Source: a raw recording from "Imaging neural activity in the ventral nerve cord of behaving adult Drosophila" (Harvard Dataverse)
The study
The authors open the dorsal thorax of adult flies to image nerve cord neurons by two-photon microscopy while the legs remain free to move on a spherical treadmill.

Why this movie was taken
It is one whole trial of many made to assess the functional properties of DNa01 descending neurons (SS00731 split-GAL4 driving GCaMP6s and tdTomato) in tethered females. Left: x-z cross-section of the neck connective, cutting axons; spots are not individually identified and may include other axons. Cyan is GCaMP6s (calcium), red is activity-independent tdTomato, white is both. Cyan rising relative to red reports calcium; shifts or changes shared by both suggest tissue motion, which is not corrected. Horizontal scale 0.145 µm/px; depth scale and the fly's left/right are unknown, and optics elongate spots. Frames are means of 2 scans, smoothed, at fixed contrast. Right: simultaneous infrared side view, one snapshot per frame, so steps and walking direction are not resolved; yellow is a computed tint on pixels that moved during that frame; black where video is missing (it covers 0.7-235.5 s). 325 frames, 0.727 s apart, 0-235.5 s. No air puff detected; behaviour is spontaneous. No control group.

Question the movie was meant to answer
Does calcium in these axons change over the trial, and do any changes bear a relation to the fly's movements?

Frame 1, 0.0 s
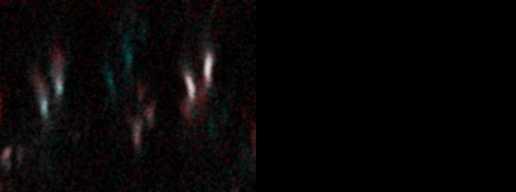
The neck connective carries descending axons from the fly's brain to the ventral nerve cord, where leg and wing motor circuits lie. DNa01 neurons have their cell bodies in the brain and send axons through this tract; in other work they are linked to walking and, more specifically, to steering (PMC12279373). When spikes travel down such an axon, voltage-gated channels admit calcium, which GCaMP6s binds and reports. That signal outlasts the spikes by roughly a second or more, so the trial can show bouts of activity but not single spikes. tdTomato fills the same axons regardless of activity, letting a true calcium rise be separated from the neck tissue shifting. The experiment asks whether calcium follows the tethered fly's spontaneous movement.

At the start, one axon profile lies on each side of the midline region. Each appears twice, as does a faint midline profile, and the copies are all separated in the same direction by 2.0-2.6 µm sideways, so each is probably a single axon or small bundle imaged twice as the neck jumped between the two averaged scans. One lateral profile carries strong GCaMP6s and tdTomato together; the other is dimmer, with GCaMP6s relatively stronger at its ventral end. Faint profiles between them are mostly GCaMP6s, while others are mostly tdTomato, so expression probably differs among axons. A single frame cannot tell resting calcium or expression level from firing, and behaviour is unknown because the video has not begun. This is a baseline for later comparison.

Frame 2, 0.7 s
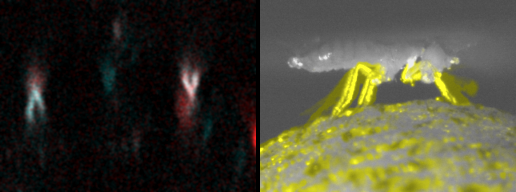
The fly is active in its first video frame: its visible legs are moving and the treadmill surface shifts beneath them, so it is probably pushing the ball, though a single snapshot cannot separate walking from struggling.

The neck connective moves too. Both markers in the axon profiles shift together by about 2 µm, and the two copies of each lateral profile have merged into one forked shape, as expected if a single axon or small bundle is caught in two positions while the neck moves. Leg and body movements or muscle contraction could pull the connective this way.

GCaMP6s still dominates part of one lateral profile, while tdTomato is relatively strong in the other, much as before. With this much displacement, no calcium rise can be claimed, and there is no earlier behaviour for comparison.

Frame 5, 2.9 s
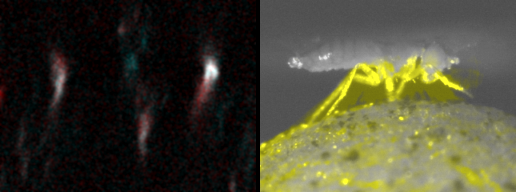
The fly keeps moving throughout, with legs repositioning and the treadmill surface shifting beneath them in every snapshot, so this is probably sustained walking rather than a brief startle. Its neck connective moves along with the body. All the axon profiles kink the same way at 1.5 s, split into paired bows at 2.2 s and end about 3 µm to one side of where they were at 0.7 s. Neighbouring axons would not reshape like this, so the tissue is probably swinging during each scan. A ventral midline profile brightens, fades and returns in both markers, better explained by motion than by firing.

The two lateral profiles also change in marker balance. GCaMP6s becomes stronger relative to tdTomato in one, turning its upper part from mixed to GCaMP6s-rich, then saturating both markers in places, while it weakens in the other. Opposite calcium changes in left and right axons could accompany turning, but motion may be bringing different axon segments into the plane, so this is only a candidate. With movement continuous, there is no rest to compare.

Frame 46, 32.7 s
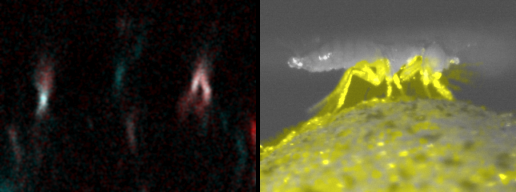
The axons on the two sides of the connective appear to change calcium in opposite directions, strengthening the earlier candidate. One lateral profile is GCaMP6s-rich at 8.0 and 13.1 s while its partner is mostly tdTomato. By 18.2-19.6 s the partner's ventral part is the GCaMP6s-rich one and the first has lost some GCaMP6s. The balance swings back by 22.5-27.6 s and reverses again by 32.0-32.7 s, when the first has lost much of its GCaMP6s but keeps its tdTomato.

The fly also pauses for the first time, with ball and legs almost still at 25.4-26.2 s. GCaMP6s then fades in the partner, leaving it tdTomato-dominated by 26.9-27.6 s, while the first profile stays GCaMP6s-positive; movement has returned by 26.9 s and the partner recovers from 28.4 s. So this short pause lowers calcium on one side only.

The neck still swings, doubling every profile at 17.4 s, but motion alone should not swap the marker balance between sides, and the GCaMP6s-rich midline profiles change little. A different axon segment entering the plane remains possible.

The swaps occur mostly while legs and treadmill move, so these changes do not simply track whether the fly moves. Each side's drive may instead vary with steering, since in other work the right-left difference in DNa01 firing is related to rotation (PMC12279373), but this side view cannot show turns.

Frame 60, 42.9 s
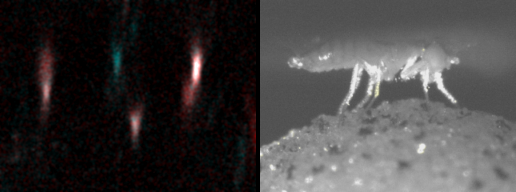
The fly stops walking again, this time more firmly, and calcium in both lateral axon profiles falls with it. While legs and treadmill are still moving, the side balance reverses again: by 36.3 s the first profile is bright and by 37.8 s GCaMP6s-rich, while its partner has lost its GCaMP6s-rich ventral part. At 41.4 s the ball has nearly stopped, yet both still carry clear GCaMP6s. At 42.2-42.9 s the legs are planted; the partner turns tdTomato-tinted, and the first loses GCaMP6s relative to tdTomato but keeps a strongly GCaMP6s-positive core. A fall within about 1.5 s is plausible for GCaMP6s once firing drops.

The profiles also become single and straighter, supporting movement as the cause of their earlier doubling. The tissue plane does shift, since the ventral midline profile is present at 41.4 s, gone at 42.2 s and back at 42.9 s, but the lateral ratio falls steadily across these changes. The midline GCaMP6s-rich profile persists, so detection did not simply dim. This fits descending drive during walking, and in electrical recordings DNa01 is hyperpolarized when the fly briefly stops (PMC12279373). The pause at 25.4-26.2 s lowered only one side, however, and a residual focus change could contribute.

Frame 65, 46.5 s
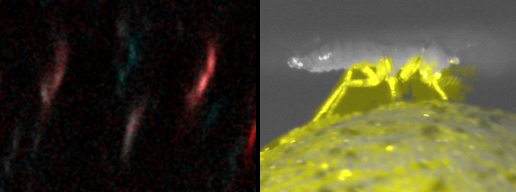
The fly stands still for about 3 s, from 42.2 to 45.1 s, and calcium in both lateral axon profiles keeps falling. GCaMP6s fades stepwise, including in the core that was still strongly positive at 42.9 s, until tdTomato dominates both profiles by 45.1 s. The marker ratio drops by more than half over the stop, a decay over seconds that fits calcium clearance and slow indicator decay after firing drops.

The connective still shifts while the legs are planted: at 43.6 and 45.1 s the profiles bend and the ventral midline one fades, and at 42.9, 44.3 and 45.8 s they straighten and it returns. Leg movement is therefore not the only cause of tissue motion; a rhythmic internal movement such as heart or gut is a guess. The lateral ratio falls across the matched positions at 42.9, 44.3 and 45.8 s, weakening a focus explanation.

Legs and ball start moving at 45.8 s and move strongly by 46.5 s, when the axons bend together again. Neither lateral profile yet shows a clear calcium rise; only a weak mixed patch appears ventrally in one. Any drive at movement onset may therefore be weak, or too recent for GCaMP6s to reveal.

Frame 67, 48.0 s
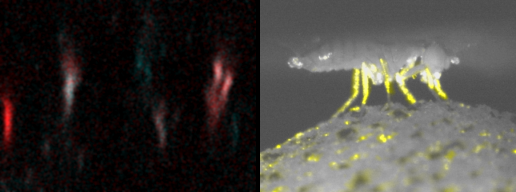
After the fly resumes moving, calcium probably rises in one lateral axon profile while its partner changes much less. The weak ventral patch seen at 46.5 s strengthens in both halves of the doubled profile at 47.2 s. By 48.0 s, this ventral part has become near-balanced to slightly GCaMP6s-rich, while its dorsal end stays tdTomato-rich. The partner gains a little GCaMP6s at 47.2 s but remains tdTomato-dominated. A rise about 1-2 s after movement onset fits calcium building up in GCaMP6s as spikes accumulate, and the one-sided response could reflect steering.

The connective has also swung sideways, bringing a tdTomato-rich profile into view at one edge, so a different axon segment could contribute. The midline GCaMP6s-rich profile does not brighten, however, arguing against a general detection change.

The strong leg and ball movement of 46.5 s has eased by 48.0 s, when the legs still move but the ball barely does. Calcium may therefore reflect the preceding movement burst, or movement other than walking.

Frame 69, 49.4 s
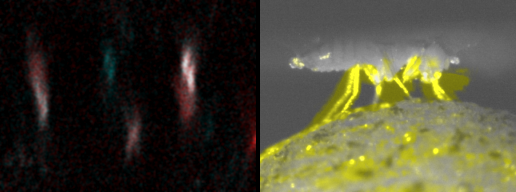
Calcium probably now rises in the lateral axon profile that lagged at 48.0 s, as the fly returns to vigorous movement. This partner goes from tdTomato-dominated, to partly mixed dorsally at 48.7 s, to near-balanced and bright there by 49.4 s, while its ventral part stays tdTomato-rich. The other lateral profile keeps its mixed ventral part without clearly rising further. Both sides therefore now carry GCaMP6s, so the one-sided response of 48.0 s may have been the start of a staggered bilateral one.

Legs and ball move strongly at 48.7 and 49.4 s, and a rise over about a second fits GCaMP6s following new spikes. This is compatible with descending drive during walking, with any left-right difference possibly reflecting steering.

The connective also swings several micrometres, and the ventral midline profile almost vanishes, then returns. Overlapping doubled images could brighten both markers but would not alone raise the GCaMP6s ratio; a different axon segment entering the plane could.

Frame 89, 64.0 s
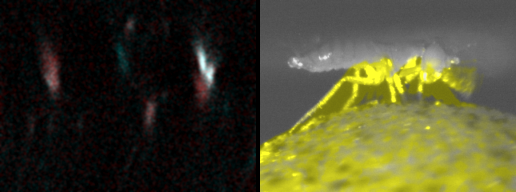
Calcium rises on both sides but not together, so the balance alternates during continued movement. The profile that recovered first after the stop leads at 52.3-53.1 s, its ventral part GCaMP6s-rich, while the one that lagged at 48.0 s is still slightly tdTomato-tinted. Both are mixed at 53.8 s. The lagging profile is then bright in both markers at 54.5 s, GCaMP6s-rich by 56.0 s, and remains so to 64.0 s. Its partner dims at 56.0 s, regains ventral GCaMP6s at 57.4-58.2 s, and is tdTomato-dominated from 60.3 to 63.2 s, still tinted at 64.0 s. The staggered bilateral response therefore lasts only briefly before the sides diverge.

The lagging side's climb is uneven and takes about 10 s, slower than GCaMP6s itself, so firing probably intensifies or persists. The tdTomato-rich ventral part of this profile barely changes, perhaps because it belongs to a less active axon. The midline GCaMP6s-rich profile does not brighten either, arguing against a detection change, although the connective still swings and doubles the profiles.

Legs and ball keep moving throughout, with the ball only slowing at 56.7-57.4 s, so movement alone does not explain the asymmetry; steering could, but turns remain unseen.

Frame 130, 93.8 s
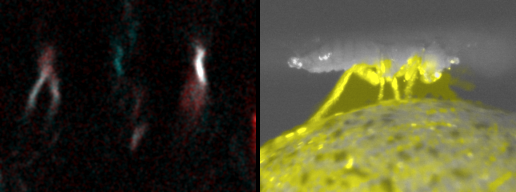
The lateral axons shift from one-sided toward shared calcium activity while the fly keeps moving, weakening any account in which only one side is driven. The profile that was tdTomato-tinted at 64.0 s is mixed ventrally within a second, GCaMP6s-rich at 67.6 s and 72.7-74.1 s, and falls back to tdTomato-tinted by 78.5-79.2 s. It then turns GCaMP6s-rich within about 1.5 s, by 80.7 s, and keeps clear GCaMP6s to 93.8 s. Its partner drops from GCaMP6s-rich to near-balanced in the same step, between 78.5 and 80.0 s, and stays bright but mostly near-balanced afterwards. Drive is therefore probably reweighted between the sides at about 80 s.

GCaMP6s changes are strongest in one profile's ventral part and the other's dorsal part, while adjoining parts remain tdTomato-rich. Each profile therefore probably holds at least two axons, only one clearly active.

Legs and ball move throughout. Ball motion is not reduced at the 78.5-79.2 s dip and is weakest at 84.3 s, when both sides carry GCaMP6s, so speed alone is a poor explanation. Changing steering remains possible but unseen; the neck's swings could also bring other axon segments into the plane.

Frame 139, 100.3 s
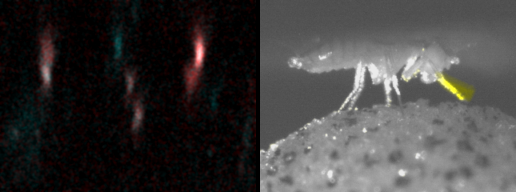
The fly stops walking again, and calcium falls in both lateral axon profiles, repeating the pattern of the stop at 42.2 s. The sides do not fall together. The profile with the active dorsal part loses GCaMP6s relative to tdTomato while the fly still walks, going from near-balanced at 94.5 s to tdTomato-tinted by 98.1-98.9 s, so its firing probably wanes before the halt. Its partner's ventral part stays GCaMP6s-rich through 98.9 s. At 99.6 s the ball is almost still, and by 100.3 s the first is tdTomato-dominated and the partner only near-balanced, a drop fast enough to suggest that firing fell near the stop, with residual calcium perhaps still clearing.

Movement does not cease everywhere: at 99.6 s the head region and forelegs still move, and at 100.3 s an appendage near the head, probably a foreleg, moves while the ball and most legs are still. Falling calcium despite that movement favours drive linked to walking over any limb movement.

The midline GCaMP6s-rich profile persists, arguing against dimmed detection. The profiles straighten and diffuse GCaMP6s appears ventrally beside the partner, so the plane shifted and may contribute.

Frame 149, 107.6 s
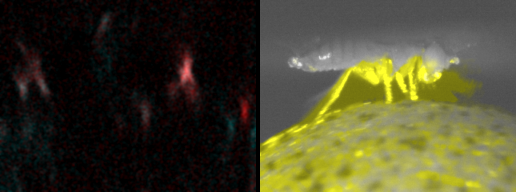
The ball stays still for about 4 s, from 99.6 to 103.2 s, and calcium keeps falling in both lateral axon profiles, much as at the 42.2 s stop. With the legs also still from 101.1 s, the GCaMP6s in one profile's dorsal core and its partner's ventral part fades, leaving both tdTomato-dominated by 102.5-103.9 s. The profiles barely move between 100.3 and 101.8 s, and the midline profiles persist through the stop, so reduced firing with calcium clearance explains this better than focus or dimming.

The legs and ball move at 103.9-104.7 s, but at 105.4 s the ball is still again while head and forelegs move, perhaps in grooming, before stronger movement from 106.1 s. Lateral calcium stays low through this head and foreleg movement, and clear GCaMP6s returns only at 107.6 s, when the partner's ventral part looks mixed in both halves of its doubled profile; the other profile is still tdTomato-dominated. GCaMP6s therefore trails the first leg movement, though walking may not have been sustained by then. The timing is uncertain because from 104.7 s the connective is displaced, the midline GCaMP6s-rich profile nearly vanishes, and the partner nearly leaves the view at 106.9 s.

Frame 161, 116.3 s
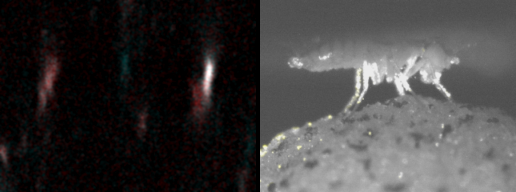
Calcium becomes strong in only one lateral axon profile, the one with the active dorsal part, while its partner loses its smaller gain. The partner's ventral part stays mixed at 109.0 and 110.5 s, supporting the tentative rise at 107.6 s on that side, but is tdTomato-dominated by 113.4 s. The other profile is still tdTomato-tinted at 111.9 s, then nears balance by 113.4 s in both halves of its doubled image. It is GCaMP6s-positive and bright at 114.1-114.8 s, while its ventral neighbour remains tdTomato-rich. This climb over about 2 s fits a new firing burst.

It comes about 9 s after movement first resumed, but that movement was irregular, with the ball often slow and the forelegs reaching out before the head from 108.3 to 111.2 s. The ball then moves increasingly from 112.7 to 114.8 s, as this calcium climbs, so the rise may accompany a return to sustained walking rather than lag behind it. Steering could explain why only one side responds, although turns are unseen and a different axon segment could contribute.

By 116.3 s the fly has stopped, yet this dorsal part is bright in both markers, perhaps near saturation. Calcium lingering after recent firing would explain this, as would continued firing; whether it decays during the pause should help separate them.

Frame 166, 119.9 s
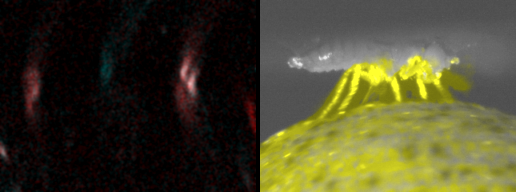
The fly stands still from 116.3 to 118.5 s, its fourth stop, and calcium in the one lateral axon profile still active at the halt decays over about 3 s. This answers the question left at 116.3 s: the calcium was probably left over from earlier firing and clearing, rather than sustained by continued firing. The active dorsal part is near-saturated in both markers at 116.3-117.0 s, then loses GCaMP6s while tdTomato stays strong, becoming tdTomato-tinted by 118.5 s and tdTomato-dominated by 119.2 s. Its position is similar at 117.0, 118.5 and 119.2 s, and the GCaMP6s-rich midline profile persists, so focus or dimmed detection is a weaker explanation. The partner, already low, also loses about half of its remaining GCaMP6s relative to tdTomato.

Legs start moving by 119.2 s, when lateral calcium is at its lowest here, and legs and ball move strongly at 119.9 s. The dorsal part then looks somewhat more mixed, but the connective has swung and doubled it, so no new rise can be claimed. The stops at 42.2, 99.6 and 116.3 s all show calcium falling on both sides, the brief pause at 25.4 s on one side only, and none shows a clear rise before movement resumes.

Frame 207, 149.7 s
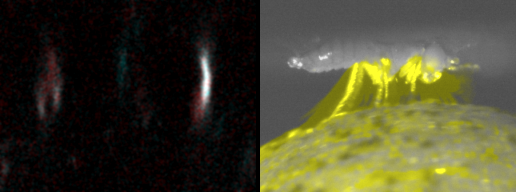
The fly keeps moving after its latest stop, and calcium recovers in both lateral axon profiles, but with shifting balance between sides. The active dorsal part of one goes from tdTomato-tinted at 119.9 s to GCaMP6s-rich by 125.0 s, in both halves of its doubled image, and stays high to 135.2 s. Its partner's ventral part gains GCaMP6s more slowly and unevenly, mixed over much of 125.0-135.2 s and clearly GCaMP6s-rich by 139.6 s, just when the first dips to near-balanced. By 149.7 s the first is bright and near-saturated again, while its partner has fallen back toward tdTomato.

This fits descending drive that returns with movement and is reweighted between sides, perhaps by steering, though turns remain unseen. The tdTomato-rich neighbour of the dorsal part again barely changes, supporting separate axons within that profile. The midline GCaMP6s-rich profile does not brighten, so detection did not simply improve, but the swinging neck could bring in other axon segments.

Legs and ball move throughout, so movement alone does not explain the side differences.

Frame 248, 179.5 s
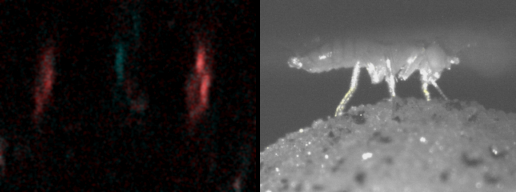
The fly's lateral axons follow two more stops, strengthening the link between their calcium and walking. While it walks at 154.8 s, one profile's active dorsal part is still bright and its partner's ventral part is mixed. The fly halts at 156.3 s and stands fully still from 157.0 to 159.2 s, with slight leg movement at 159.9 s. The partner's GCaMP6s falls at the halt itself and is tdTomato-dominated by 157.8 s; the dorsal part lags, staying bright to about 157.8 s and only turning tdTomato-tinted by 158.5-159.9 s. Firing on the two sides may therefore end at different times.

As the fly walks again at 160.7 s, GCaMP6s already rises in the dorsal part, which is GCaMP6s-rich by 162.1 s, whereas its partner only begins to recover about 2 s later and nears balance ventrally by 168.7-174.4 s. The unequal recovery still allows steering-related drive. A second halt begins at 175.9 s. Both sides then decline together over about 3 s, and at 179.5 s, with the legs planted apart from faint twitches, both are tdTomato-dominated. Calcium thus falls mainly from each halt onward rather than well before it.

The connective kinks and shifts even at rest, and the ventral midline profile comes and goes in nearly every second frame whether lateral GCaMP6s is high or low, so a focus explanation is weak. The midline GCaMP6s-rich profile persists at rest, so detection did not dim.

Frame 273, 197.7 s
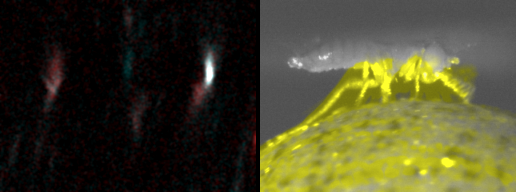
The fly's lateral axons stay low in calcium while it stands, its longest rest, then recover once it moves again, one side leading and outlasting the other. From 179.5 to 183.9 s the legs are planted and tdTomato dominates both lateral profiles at a steady low level. At 184.7 s legs and ball begin to move with no clear calcium change; by 185.3 s they move strongly, and one profile's active dorsal part is bright and nearly mixed, while its partner remains tdTomato-dominated until about 187.6 s. By 189.0 s the first is GCaMP6s-rich in both halves of its doubled image, and the partner's ventral part has gained clear GCaMP6s. The partner stays mixed at 191.9 s but falls back toward tdTomato by 194.8-197.7 s, while the first stays high, near-saturated at the end.

This repeats the recovery after earlier stops and fits walking-related descending drive weighted differently on each side, perhaps by steering, which remains unseen. No rise precedes movement, but the first one follows it by about one frame, too close for GCaMP6s to show whether firing or movement came first. The connective has swung sideways, bringing a tdTomato-rich profile in at one edge, so other axon segments could contribute, but the midline GCaMP6s-rich profile shows no matching rise.

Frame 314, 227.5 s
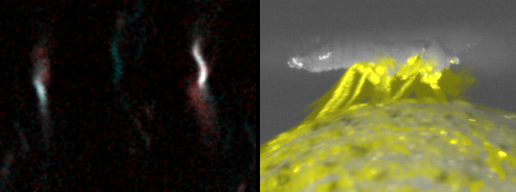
The fly walks with only brief slowing, and both lateral axon groups carry calcium whose balance keeps shifting. The profile with the active dorsal part is bright for most of 197.7-227.5 s, GCaMP6s-rich at 202.1 s, so firing is probably sustained or repeated, but it turns tdTomato-tinted twice, at 210.8 s and 218.1-218.8 s. The partner's ventral part is mixed to GCaMP6s-rich by 199.9-202.8 s, falls back to tdTomato-dominated by 207.9 s, then climbs to GCaMP6s-rich from 215.9 to 219.6 s and again at 227.5 s, dipping between. The second dip of the dorsal side thus coincides with the partner's peak, as reweighted drive would predict.

The first dip follows a near-pause of the ball at 210.1 s, so it may reflect reduced walking. The second comes while the ball is only slowed, and the partner rises rather than falls, so walking speed does not readily explain it; steering remains possible but unseen.

The ventral midline profile comes and goes in nearly every second frame, showing the tissue plane rocking, yet the partner stays GCaMP6s-rich at 217.3, 218.1 and 218.8 s whether that profile is absent or present. A different axon segment entering the plane is therefore a weaker explanation.

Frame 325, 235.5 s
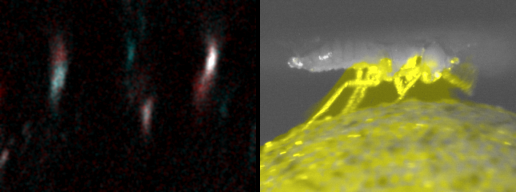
The fly walks or struggles to the end of the trial, and both lateral axon groups still carry calcium, so descending drive probably continues on both sides. The profile with the active dorsal part stays bright, near saturation in both markers, which could hide ratio changes. Its partner's ventral part remains GCaMP6s-rich, most clearly at 230.4-232.6 and 234.8-235.5 s, apart from a brief, inconclusive dip to near-balanced at 233.4-234.0 s.

The ventral midline profile keeps coming and going in about every second frame, in both markers, while the partner stays high in frames with and without it. This rocking of the tissue plane therefore does not account for the partner's signal, although the connective still swings.

Over the trial, lateral calcium falls when the fly rests and recovers after movement resumes, without clearly preceding it. This fits walking-related drive, but not proof that these axons start walking. The changing side balance remains unexplained; steering is a guess, since turns were never resolved.

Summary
DNa01 axons carry commands from the brain through the neck to leg motor circuits. Spikes admit calcium, which GCaMP6s reports with a lag, while tdTomato marks axons regardless of activity. The fly moved for most of the trial, and its connective swung, often doubling the axon profiles and rocking the imaged plane in nearly every second frame, even at rest. While the fly moved, calcium shifted repeatedly between the two lateral axon groups: one led at 8.0-13.1 s, the other at 18.2-19.6 and 32.0-32.7 s. The fly stopped six times (25.4-26.2, 42.2-45.1, 99.6-103.2, 116.3-118.5, 156.3-159.9 and 175.9-183.9 s). At the brief first pause only one side lost GCaMP6s; at the other five both declined over about 2-4 s, though at 156.3 s one side fell with the halt and the other about 2 s later. Calcium recovered after movement resumed, often unequally: one side rose within a frame of strong movement at 185.3 s, the other about 3 s later. Both remained active at 235.5 s. Firing therefore probably fell around stops and returned during walking, with a changing weight on each side.

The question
The movie answers it partly. Lateral calcium very probably changes: GCaMP6s falls relative to tdTomato at nearly matched axon positions (42.9-45.8, 100.3-101.8 and 117.0-119.2 s), while the midline GCaMP6s-rich profiles persist. It is related to movement: the median GCaMP6s/tdTomato ratio roughly halves at rest on both sides, and follows movement best with a delay of about 1-2 s. A second trial of this fly and one of another fly also show lower ratios at rest, more weakly on one side of the second trial. Electrical recordings likewise find DNa01 hyperpolarized when flies briefly stop (PMC12279373). The relation is loose. One side declined before the 99.6 s halt, one stayed high through the 25.4 s pause, and during movement the two sides vary almost independently. Tissue motion and saturation limit ratio readings; turning, walking direction and causation cannot be judged from this side view.

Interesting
1. The balance between sides reverses during movement (13.1-19.6, 52.3-60.3, 78.5-80.7, 135.2-139.6 and 214.5-218.8 s). This could be steering-related drive, since right-left differences in DNa01 firing are related to rotation in recordings (PMC12279373). I am fairly sure of the asymmetry, which does not follow the rocking of the plane, but unsure of its cause. Bilateral imaging with ball-rotation tracking would test it.

2. Calcium changes are concentrated in part of each lateral profile, dorsal on one side and ventral on the other, beside persistently tdTomato-rich parts (64.0, 93.8, 235.5 s). Active DNa01 axons may lie beside quieter or low-GCaMP6s axons. I am moderately sure; single-cell labelling and tracing would identify them.

3. Calcium never clearly rises before movement, but the delay varies: within a frame of strong movement at 160.7 and 185.3 s, 1-2 s after the 42.2 s stop, and longer after the 99.6 s stop, when head and forelegs moved, perhaps in grooming, and the ball turned irregularly. These axons may support or steer walking rather than start it, or may be driven mainly by sustained walking. My confidence is low, since GCaMP6s is slow and one-frame delays leave the order of firing and movement open. Electrophysiology at walking onset, plus activation and silencing, would test it.

